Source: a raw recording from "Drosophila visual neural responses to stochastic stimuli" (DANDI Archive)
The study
The authors image neurons in the optic lobe of living fruit flies during visual stimulation and alter ion channel expression in single cell types, to ask how the timing of excitatory and inhibitory inputs relates to the speed tuning of motion detection. Mi1 neurons are excitatory medulla inputs to the direction-selective T4 cells, which respond to light edges.

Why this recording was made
It is one of many and was not chosen for what it shows; it may be uneventful. It comes from a female control fly with no manipulation listed (Mi1_GC6f); other flies in the collection overexpress the potassium channel slowpoke in Mi1. Mi1 neurons carry GCaMP6f, which brightens as calcium rises. One grey panel of two-photon fluorescence (930 nm excitation). The clip runs 0 to 59.69 s in 195 frames, each an average of 4 raw frames (about 0.31 s), so faster changes are blurred. Times assume 13 Hz imaging; the file's series header says 3 Hz, taken to be an error. Stored frames appear already motion-corrected, which can leave black margins and jumps; bleaching is uncorrected. Light smoothing, fixed contrast, enlarged 2x; scale not recorded; the view may be rotated or mirrored. Visual stimuli were used in the session, but what was shown during this clip is not stored. Horizontal stripes or uniform flicker are probably stray stimulus light.

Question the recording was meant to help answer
How does calcium in unmanipulated Mi1 neurons vary over time during visual stimulation, as a reference for flies with altered channel expression?

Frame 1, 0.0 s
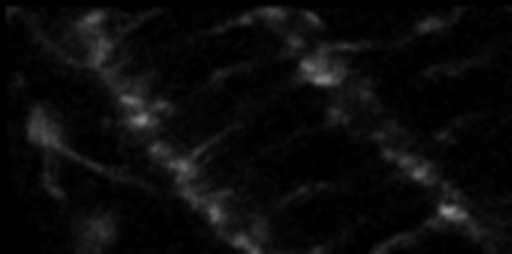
Mi1 neurons carry the brightening (ON) signal through the fly's medulla, one cell per visual column. In other work, L1 drives them through sign-inverting glutamatergic synapses, so light depolarises them, calcium enters and they release acetylcholine deeper in the medulla, including onto T4 dendrites in layer M10. T4 compares this excitation with differently timed inputs from neighbouring columns to compute motion direction. Each Mi1 has a cell body outside the neuropil and arbors in layers M1, M5 and M9/10. This control fly shows how calcium varies with native channels, the reference for flies in which extra slowpoke, a calcium-activated potassium channel, may reshape response timing.

Here a soma sends its primary neurite toward the nearer of two beaded bands, so that band is probably M1. Thin axons cross to the second band, and some faint processes continue beyond it, which suggests M5, with the T4-contacting terminals out of view.

GCaMP6f is brightest in a few arbor swellings in both layers and dim in the soma and connecting axons. That fits calcium entering mainly at synaptic arbors, but one frame cannot separate calcium from indicator amount or focus. Whether these columns are resting or responding is still open.

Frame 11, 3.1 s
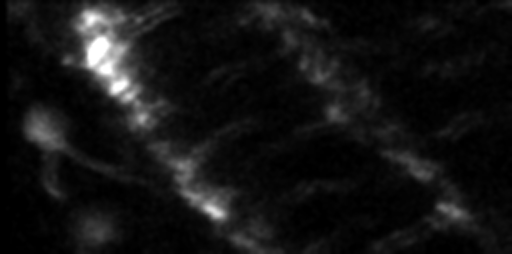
A group of neighbouring Mi1 neurons takes up calcium abruptly. Their probable M1 arbors stay dim through 2.5 s, start rising at 2.8 s and reach about six times rest by 3.1 s, some beyond the display range. A second M1 spot farther along the same layer, separated by quiet arbors, starts about 0.3 s earlier and rises about 2.5-fold. Adjacent columns represent adjacent points in visual space, so a local light increment could depolarise just these cells and open voltage-gated calcium channels. However, the gaps between arbors stay dark, without the stripes or flicker of stray stimulus light, so spontaneous activity is an equal candidate; the cause is open.

The steady baseline before the flare suggests these columns were near rest, answering the question left open at 0 s. The visible M5 arbors do not flare, and one cluster dims. The axons of the brightest columns head out of view, so their M5 arbors are probably not imaged and signal spread to deeper layers cannot be judged. The dimming could reflect lower calcium, perhaps from surround inhibition, or a slight focus shift. The first soma only drifts up, as it has since the start, consistent with calcium entering mainly at the arbors.

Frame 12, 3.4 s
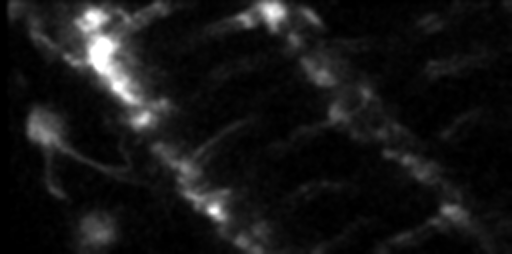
The flared Mi1 arbors in probable M1 keep their calcium high for a second frame, and the brightest swellings now run together along the layer. Calcium is probably still entering or clearing slowly; GCaMP6f's own decay, lasting hundreds of milliseconds, would also prolong the signal.

An M5 cluster at the end of the layer nearest the flared columns brightens sharply, along with the axon stretch leading to it, while most other M5 arbors change little. This could be calcium rising in the M5 arbor of an active column, but the frames do not trace that axon back to a flared M1 arbor.

The imaged plane probably shifted too: the soma's neurite sharpens, and a thin process beside the flared arbors becomes visible. The apparent one-frame M1-to-M5 delay is therefore not evidence of conduction time, and the M5 dimming at 3.1 s is now better explained by focus than by surround inhibition. The M1 flare persists despite the shift, favouring a real calcium rise, though its size is uncertain.

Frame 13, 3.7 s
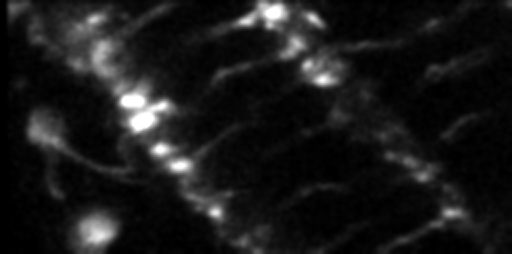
Calcium activity is moving from column to column through the Mi1 array. The M1 arbors that flared first have lost about half their signal, while the next arbors along the layer, including two small ones that were dim at 3.4 s, are now very bright. In M5, clusters next to the one that brightened earlier have risen too, in the same order along the layer. A newly bright axon stretch meets one of these and roughly lines up with the active M1 arbors, suggesting that whole columns are responding, though the link is not continuous.

A second soma nearly triples its signal within this frame while the first holds steady. A common focus shift would not pick out one soma, so calcium is probably rising in the cell body of an active column.

Because neighbouring Mi1 cells view neighbouring points, a light edge or bar sweeping across the eye would drive them in this sequence, and such staggered excitation is what T4 compares to compute direction. Still, the tissue shows no stray stimulus light, so activity spreading without a stimulus remains possible.

The rapid fall weakens my earlier suggestion of slow calcium clearance. Several axons sharpen, so movement may exaggerate some changes, but it would not easily explain the matching sequence in both layers.

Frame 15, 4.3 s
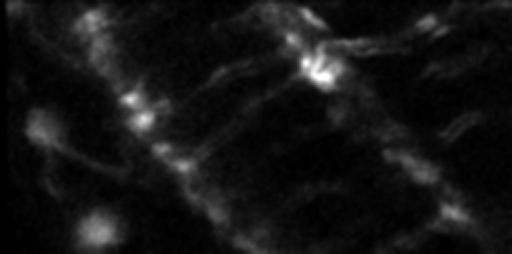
The second group of Mi1 columns is ending its response. Their M1 arbors hold high calcium through 4.0 s, then lose about half of it by 4.3 s. The second soma, which reached nearly seven times its starting signal at 4.0 s, falls by about 40% with them, so calcium in this cell body swings as strongly as in the arbors; the first soma hardly takes part. The fall probably reflects waning excitatory drive and calcium being pumped out.

In M5, the clusters that brightened first fade as the next one climbs, peaks around 4.0 s and stays bright, along with processes leading deeper. A faint axon now runs almost continuously from the small M1 arbors to this cluster, strengthening the case that whole columns respond. M5 calcium apparently outlasts M1 calcium, perhaps through different clearance or channel makeup, but several columns may contribute, and doubled axon outlines suggest movement during averaging that could exaggerate the M1 drop.

Columns farther along the layer do not flare in turn; the M1 spot there that rose with the first group has already fallen. The handover has therefore stopped after two neighbouring groups, which a short sweep, separate local inputs or spreading spontaneous activity could each explain.

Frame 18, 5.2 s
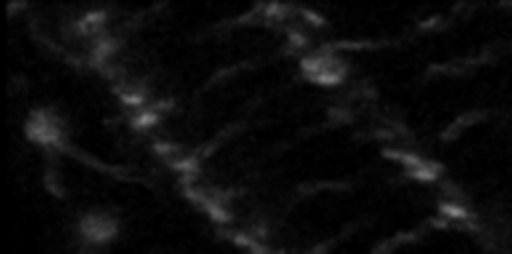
The responding Mi1 columns are returning toward rest. The M5 cluster that outlasted M1 loses most of its excess calcium signal by 4.6 s, then fades more slowly through 5.2 s, while its axon stretches also dim. Calcium entry has probably largely stopped as drive wanes, leaving pumps and exchangers to clear the remainder; GCaMP6f's own decay would stretch this tail, so the true calcium fall may be quicker.

M5 clusters farther along the layer stay about as bright, which argues against bleaching or a uniform focus loss. Movement blurs the arbors at 4.6 s, but they sharpen by 4.9 s without regaining brightness, so blur alone does not explain the fall. The second soma drops from about four times its starting level to 1.6 times by 5.2 s, trailing the M1 arbors by a frame or so, which fits calcium clearing from the cell body of a column that took part. The first soma changes much less.

No further columns flare, so the whole handover lasted about two seconds. M5's longer signal now looks like a delay of under a second, not sustained activity.

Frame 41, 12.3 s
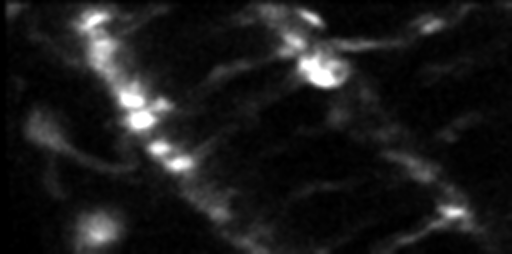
The same neighbourhood of Mi1 columns responds again after several seconds near rest. Calcium creeps up in the end M1 arbors by 11.1 s and reaches about five times rest in the outermost of them by 12.0 s, while the M1 arbors next along are still low. One frame later, at 12.3 s, those neighbours surge to four to five times rest together with the M5 clusters nearest them and the axon stretches between, as the outermost arbors begin to fall. Activity has thus passed along the M1 layer in the same order as in the first response. Farther along, M1 arbors and one M5 cluster change little, so the activity is local.

The tissue still shows no stripes or jump of stray display light; the faint glow between arbors only follows the labelled cells. Spontaneous activity spreading between columns, or a small, dim moving stimulus whose light does not leak in, would both fit.

The second soma more than doubles in this frame, as in the first response, so it belongs to an active column, with calcium reaching or entering the cell body. The first soma stays near its earlier level while its neurite looks different, so some movement makes exact amplitudes uncertain.

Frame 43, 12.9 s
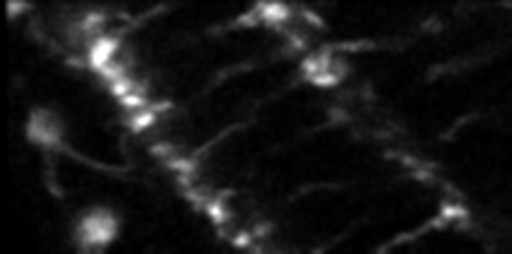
The second Mi1 response now runs back the way it came. The M1 arbors that peaked at 12.3 s lose most of their signal by 12.9 s, the brightest pair holding to 12.6 s, and the large M5 cluster falls too. Meanwhile M1 arbors toward the end of the layer, which had been active just before and were fading at 12.6 s, flare a second time, and the M5 cluster at the same end climbs to its peak. In M5 this order is the reverse of the first response, when the end cluster led.

M1 arbors farther along the opposite way also brighten, starting at 12.6 s, so a single sweep in reverse does not explain everything. A light source moving out and back could do this, but no stimulus light is detectable in the tissue; recurrent activity between neighbouring columns is the other possibility. Doubled axons at 12.6 s and sharper processes at 12.9 s show movement, which could exaggerate these exchanges without creating an order shared by both layers.

The second soma peaks at 12.6 s at about six times rest, level with or one frame after its neighbourhood's arbors, then dims, strengthening its link to an active column.

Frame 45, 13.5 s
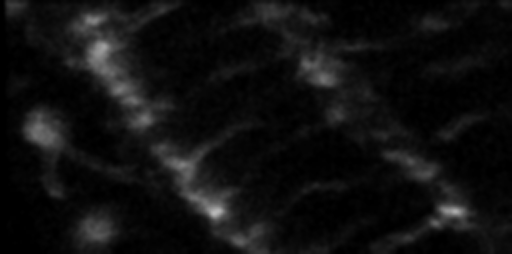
The second response is ending in the Mi1 columns, and calcium falls in a staggered order. The small M1 arbors that were bright at 12.9 s and the M5 cluster at the end of its layer drop sharply by 13.2 s, while the M1 arbors toward the end of that layer climb a little further, to about five times rest, and then lose half of it by 13.5 s. M1 arbors farther along the other way are still about twice rest. Excitatory drive has probably ended earlier in some columns than in others, leaving calcium to be pumped out. The end M1 arbors, which opened this response and then flared again last, are among the last to fall, so the active spot has returned to where it started.

Most M5 signal falls before these M1 arbors do, the opposite of the first response, so the longer M5 signal noted at 5.2 s is not a consistent property of these layers; column pairing is too uncertain to compare cells directly.

M5 arbors farther along change less, arguing against bleaching. The second soma keeps clearing its calcium while the first holds roughly steady, so a general loss of focus is not the main cause of the last drop.

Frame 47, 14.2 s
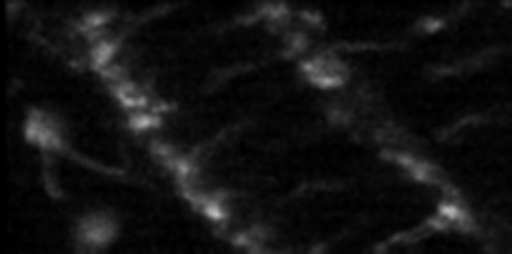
The Mi1 columns finish their second response and, by 14.2 s, begin to answer light arriving at the eye. By 13.8 s most M1 and M5 arbors are back near rest, the tail of calcium being pumped out together with GCaMP6f's own decay; only the M1 arbors farther along remain somewhat raised.

At 14.2 s the gaps between arbors brighten for the first time, more than doubling within one frame, the mark of display light leaking into the detector. In the same frame M1 arbors along the whole imaged layer and several M5 clusters gain signal, up to about 60% in single arbors, far more than the added background. Light relieves inhibition from L1 and depolarises Mi1, so calcium should start rising within this averaged frame. The gain includes columns that the two earlier surges left quiet, which fits a broad light increment better than a return of the local activity. The two earlier surges came before any such light was detectable, so they were not responses to this display coming on.

Some axons also sharpen, so a small plane shift may add to the change.

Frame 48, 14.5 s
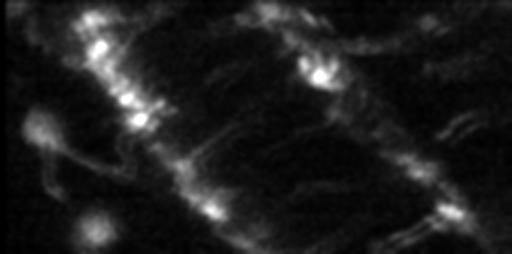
The Mi1 columns respond to light coming on. Stray display light, first detectable at 14.2 s, has now risen to over four times its 13.8 s level, and calcium rises in the same frame along the whole imaged M1 layer, in the near and far M5 clusters and in both somata. In other work Mi1 answers a full-field light step with just such a rise, as light relieves glutamatergic and GABAergic inhibition of the ON pathway [PMC6845231]. This is the first response here with a visible cause.

The columns do not respond equally. M1 arbors toward the end of the layer reach about five times rest, and those farther along, weak in the earlier surges, now reach about three times rest. The M1 arbors between them, which rose about fivefold in both earlier surges, reach less than twice rest, and the axon stretch active then stays dim. This display therefore drives a different mix of columns from the earlier surges, perhaps because some of those columns view points outside it, so the surges probably had another origin.

Doubled axons show movement during averaging, but smearing would dim small swellings, so sharper focus is an unlikely cause. The rise at 14.2 s was this response's start.

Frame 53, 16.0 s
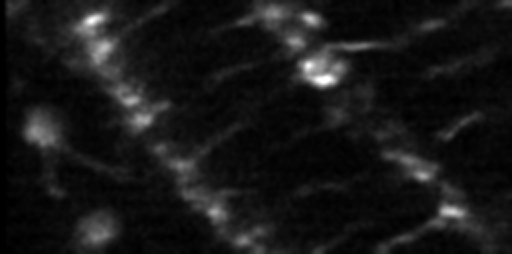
The response peaks and then decays in the Mi1 columns although the light stays on. Calcium is highest in M1 at 14.5 to 14.8 s, has fallen halfway to rest in most M1 arbors by about 16 s, and the arbors decline roughly together. Stray light and its regular stripes persist throughout, so the fall is adaptation, not the end of the stimulus. In other work Mi1 likewise gives a transient to a 5 s full-field light step and settles to a plateau within about 2 s [PMC6845231], as expected of a cell with a fast, biphasic filter that favours changes in light over steady level. Gradual inhibition, calcium-activated potassium channels or adaptation upstream could all contribute; slowpoke is one of these channels.

The large M5 cluster remains bright at 16.0 s and falls more slowly than M1, as does a smaller cluster beside it. These M5 arbors may hold calcium longer than M1 under steady light, though their outlines and the process leading deeper sharpen while the first soma's neurite fades, so focus may add to the difference.

The second soma rises and falls with the arbors, its decline slightly late, as in the earlier responses.

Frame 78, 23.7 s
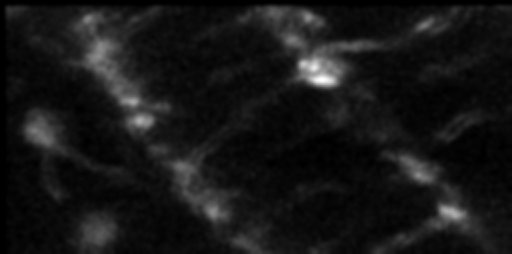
The Mi1 columns finish adapting to the steady light, then respond again as the light begins to vary. M1 arbors keep dimming until about 18.5 s, when most are within 50% of their dark resting level. From about 19 s the regular stripes of stray light give way to irregular swings in background brightness, a sign that the display is changing. By 20.0 s M1 arbors along the whole layer jump together and then stay at roughly two to three and a half times rest through 23.1 s, with peaks near 20.2, 21.9 and 22.8 s. The far M5 clusters and, more weakly, the second soma join in.

Because most columns rise together and the change starts with the light, repeated light increments are probably depolarising Mi1 through the lamina. An axon crossing between the layers keeps its brightness, so a general change of imaged plane does not explain the gain, although movement still blurs single frames.

The large M5 cluster never returns to rest. It stays at nearly twice its dark level through the steady light and climbs further with the varying light, so its slow signal at 16.0 s was the start of sustained calcium, like the plateau reported for Mi1 under maintained light [PMC6845231], probably with some help from focus.

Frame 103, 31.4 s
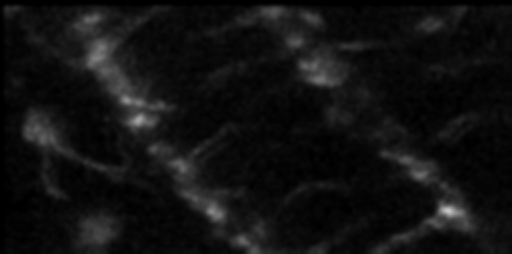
The Mi1 columns fall silent when the light stops varying and respond again, more weakly, when it resumes. At about 24.3 s the regular stripes of steady stray light return, and within one or two averaged frames the M1 run drops by more than half to near its resting level. It stays there for five seconds. Mi1 therefore reports changes in light more than its mean level, since the average background hardly differs between the two states.

At 29.2 s the stripes vanish again. At 29.5 s M1 arbors along the layer double for a single frame, together with the large M5 cluster, then fall as the light dips and climb again at 30.8 s. By 31.4 s they are still up to twice their steady-light level. These gains are smaller and less sustained than those after 20 s, perhaps through adaptation or because the light pattern differs; the somata hardly follow.

The large M5 cluster loses much of its brightness in step with M1 at 24.3 s, then fades a little further. Its long elevation therefore depended largely on the varying light, with calcium clearing once drive waned, although local tissue tilt may add to the later, slower part. The far M5 cluster holds up better, arguing against bleaching.

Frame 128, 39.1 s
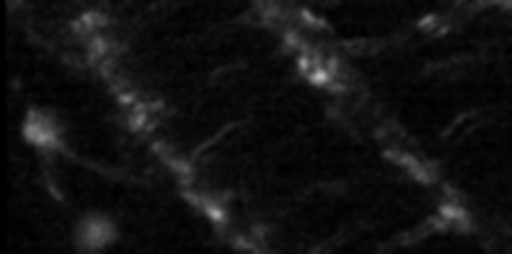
The Mi1 columns keep responding while the light varies, then settle when it becomes steady. M1 arbors run at two to three times their steady-light level from 31.7 to 33.5 s, with the far M5 clusters briefly brighter at 32 s. At about 34.2 s the regular stripes of steady stray light return, and M1 drops to rest by 34.8 s and stays there. The large M5 cluster takes only a small part in this response, unlike earlier ones.

Under the steady light that cluster then gains signal alone. It is dim at 35.1 s, almost three times brighter by 36.3 s together with the process leading deeper, and partly fades by 37.8 s; only the outermost M1 arbors brighten, around 36.6 s. No change in the background light accompanies this, so it is not the shared light response. A spontaneous rise in one or two columns could do it, with their M1 arbors partly out of plane. Refocusing is as likely: by 39.1 s the cluster has resolved into separate swellings and the first soma's neurite has faded. The far M5 cluster is also much dimmer than at 32 s.

This episode shows that not every change in the large cluster reports light.

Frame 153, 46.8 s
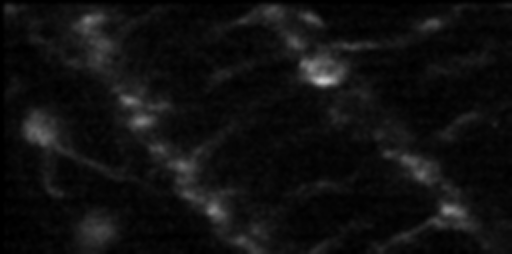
The Mi1 columns respond as the light varies once more, in a series of short pulses. The steady stripes end at about 39.4 s; the background dips and then brightens at 40.0 s, and one frame later, at 40.3 s, the M1 run about doubles and the large M5 cluster does too, with arbors farther along joining. The pulse is largely gone by 41.5 s. Further pulses follow at 43.1 to 43.4 s and 44.0 to 44.3 s, each with a bright background. Mi1 calcium thus follows light changes within a few tenths of a second, as expected if lamina signals relieve its inhibition at each brightening.

Both somata rise over the same period and peak at 43.1 s, the second at about three times its preceding steady level. Calcium may reach the cell bodies, but the two change together and the first soma climbs before the arbors do, so tissue movement probably adds to it. The pulse after 44 s favours the large M5 cluster over the somata, again suggesting some movement.

At 44.6 s the stripes of steady light return, and M1 falls by about half in that frame. The dimming seen at 45.5 s is therefore mainly the end of light drive, with arbors back at their steady-light level by 46.8 s.

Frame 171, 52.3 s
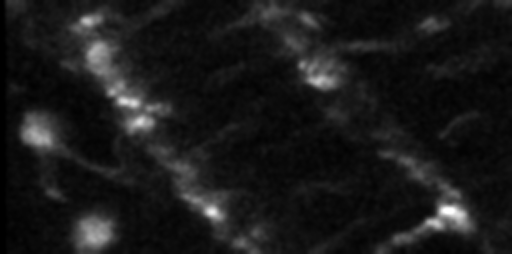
The Mi1 columns respond again as the display light resumes its changes. Under steady light the M1 run and large M5 cluster stay at their lowest until about 49 s. At 49.2 s the stripes of steady stray light vanish, and by 49.5 s M1 arbors along the whole layer have roughly doubled. They then fluctuate and climb to 52.3 s, when the background is the brightest of this period and the middle M1 arbors stand at about twice their steady-light level. Successive brightenings are probably depolarising Mi1, with calcium partly building up between them.

The second soma rises with the arbors, to about three times its steady-light level by 52.3 s, and the first follows more weakly. Both could carry calcium, although several axons and the first soma's neurite fade at the end, so a changing plane may add to it.

The large M5 cluster gains too, peaking around 51.4 s, but less than after 14.5 s. The far M5 cluster had already begun brightening at 47.4 s, before the light changed, so part of its rise reflects focus or local activity; it still climbs further with M1.

The onset with the light, for the fourth time since about 19 s, makes this a genuine response, not bleaching or refocusing alone.

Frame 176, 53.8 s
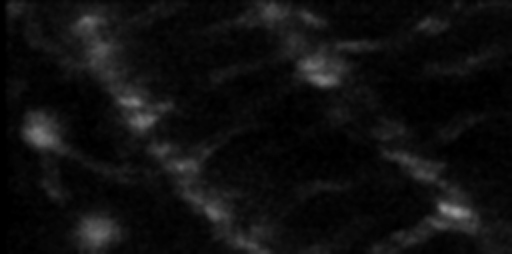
The Mi1 response to varying light peaks and then ends. Calcium is highest at 52.6 s in most of the M1 run, the large M5 cluster and the far M5 cluster, one frame after the brightest background. It drops at 52.9 s, partly rebounds in M1 at 53.2 s as the background stays high, then falls as the light dims. By 53.8 s the stray light has dropped by more than a third in one frame, and M1 loses about a third of its signal with it, while both M5 clusters and the second soma fall too. Mi1 is an ON cell, so a darkening should restore its inhibition and stop calcium entry, leaving pumps to clear the rest.

The arbors do not fall at exactly the same rate. The large M5 cluster, resolved into a ring of swellings, stays bright through 53.5 s when M1 is already declining, a further hint that it holds calcium longer. Movement also plays a part: the first soma's neurite and several axons sharpen earlier, and the arbors lose detail at 53.8 s.

The agreement between light and calcium makes loss of drive the main cause of this fall, with blur exaggerating it.

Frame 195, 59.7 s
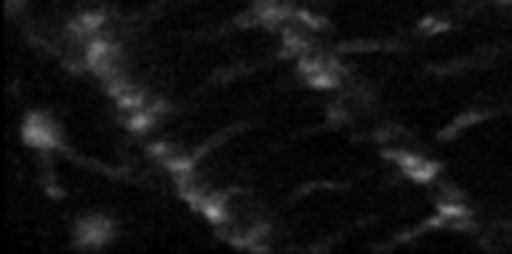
The Mi1 columns rest under steady light and begin to stir again in the last frame. From about 54.2 s regular stripes mark unchanging stray light, and the M1 run stays near its lowest level for five seconds, with the second soma equally quiet. In the last frames the stripes fade, as they did before each earlier light response, and at 59.7 s M1 arbors along the layer gain 40 to 80% together. The next response is probably starting, though one frame cannot show it.

Arbors beside the far M5 cluster brighten earlier, from 58.8 s, while the light is still steady, together with a process heading deeper. Spontaneous calcium in one or two columns could do this; a plane shift is as likely. The far M5 cluster flares at 54.8 s and dims by 55.7 s, when the large cluster is also faint and then recovers by 57.8 s. These unmatched changes are not the shared light response.

Over the clip, the local surges near 3 and 12 s came before any display light was detectable, the surge at 14.5 s followed light onset, and four weaker, broader episodes followed varying light about every ten seconds. These later episodes are the useful reference for Mi1, within the limits set by averaging and tissue movement.

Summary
Mi1 neurons carry the brightening signal through the medulla, one cell per visual column. In other work, light relieves glutamatergic and GABAergic inhibition in the ON pathway [PMC6845231], so Mi1 depolarises, calcium enters and acetylcholine reaches T4. Here Mi1 arbors in two layers, probably M1 and M5, start near rest with no stray stimulus light detectable. Before any such light appears, a local group surges at about 3 s and hands activity to neighbouring columns by 3.7 s; the same neighbourhood surges again from about 11.7 s, passing activity along the layer and back by 13.2 s. Display light leaks in from 14.2 s, and at 14.5 s calcium rises along the whole imaged M1 layer and then decays while the light stays on. After that the stray light alternates about every 5 s between steady and varying. M1 arbors rise during each varying period, about 19 to 24, 29 to 34, 39 to 44 and 49 to 54 s, and return near rest in each steady one. Tissue movement adds to many later changes but does not set this rhythm.

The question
The movie answers in part. Unmanipulated Mi1 calcium is low under darkness and under steady light once adapted. It rises about three- to fivefold in most M1 arbors at light onset, falling halfway to rest by about 16 s, and averages roughly 1.5 to 2 times its steady-light level in responsive M1 arbors while the light varies, following light changes within about one 0.31 s frame. Mi1 thus reports change more than mean level. Another clip of this fly shows the same cycle, with Mi1 brighter in the varying half. The two earlier surges, each arbor active for about a second or less above half height, are not explained by detectable display light and should be kept apart when comparing with slowpoke flies. The actual stimulus pattern is missing, and averaging, indicator decay, display saturation and focus shifts limit kinetics and amplitudes; speed tuning cannot be measured.

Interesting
First, the two surges in apparent darkness moved from column to column, and some M1 arbors that rose fivefold in them rose less than twofold at light onset. Spontaneous activity spreading between columns could cause this, as could a small, dim moving stimulus. Confidence is high for the sequence, low for its cause. Recording in verified darkness, then with small moving bars, would separate these.

Second, the second soma rose about five- and sixfold in the dark surges and threefold at light onset, with or one frame after the arbors. Calcium may enter or reach the cell body of an active Mi1 neuron, not only its synapses. Confidence is moderate to high for the surges, lower later, when both somata also vary with focus. Sparse labelling and volumetric imaging of single Mi1 cells would test it.

Third, the large M5 cluster stayed near or above twice its dark level from 14.5 to 24 s, while M1 adapted, and also rose alone near 36 s under steady light. M5 may hold calcium longer than M1, but tissue tilt could contribute. Confidence is low. A reference fluorophore, combined with voltage imaging in both layers, would separate these.

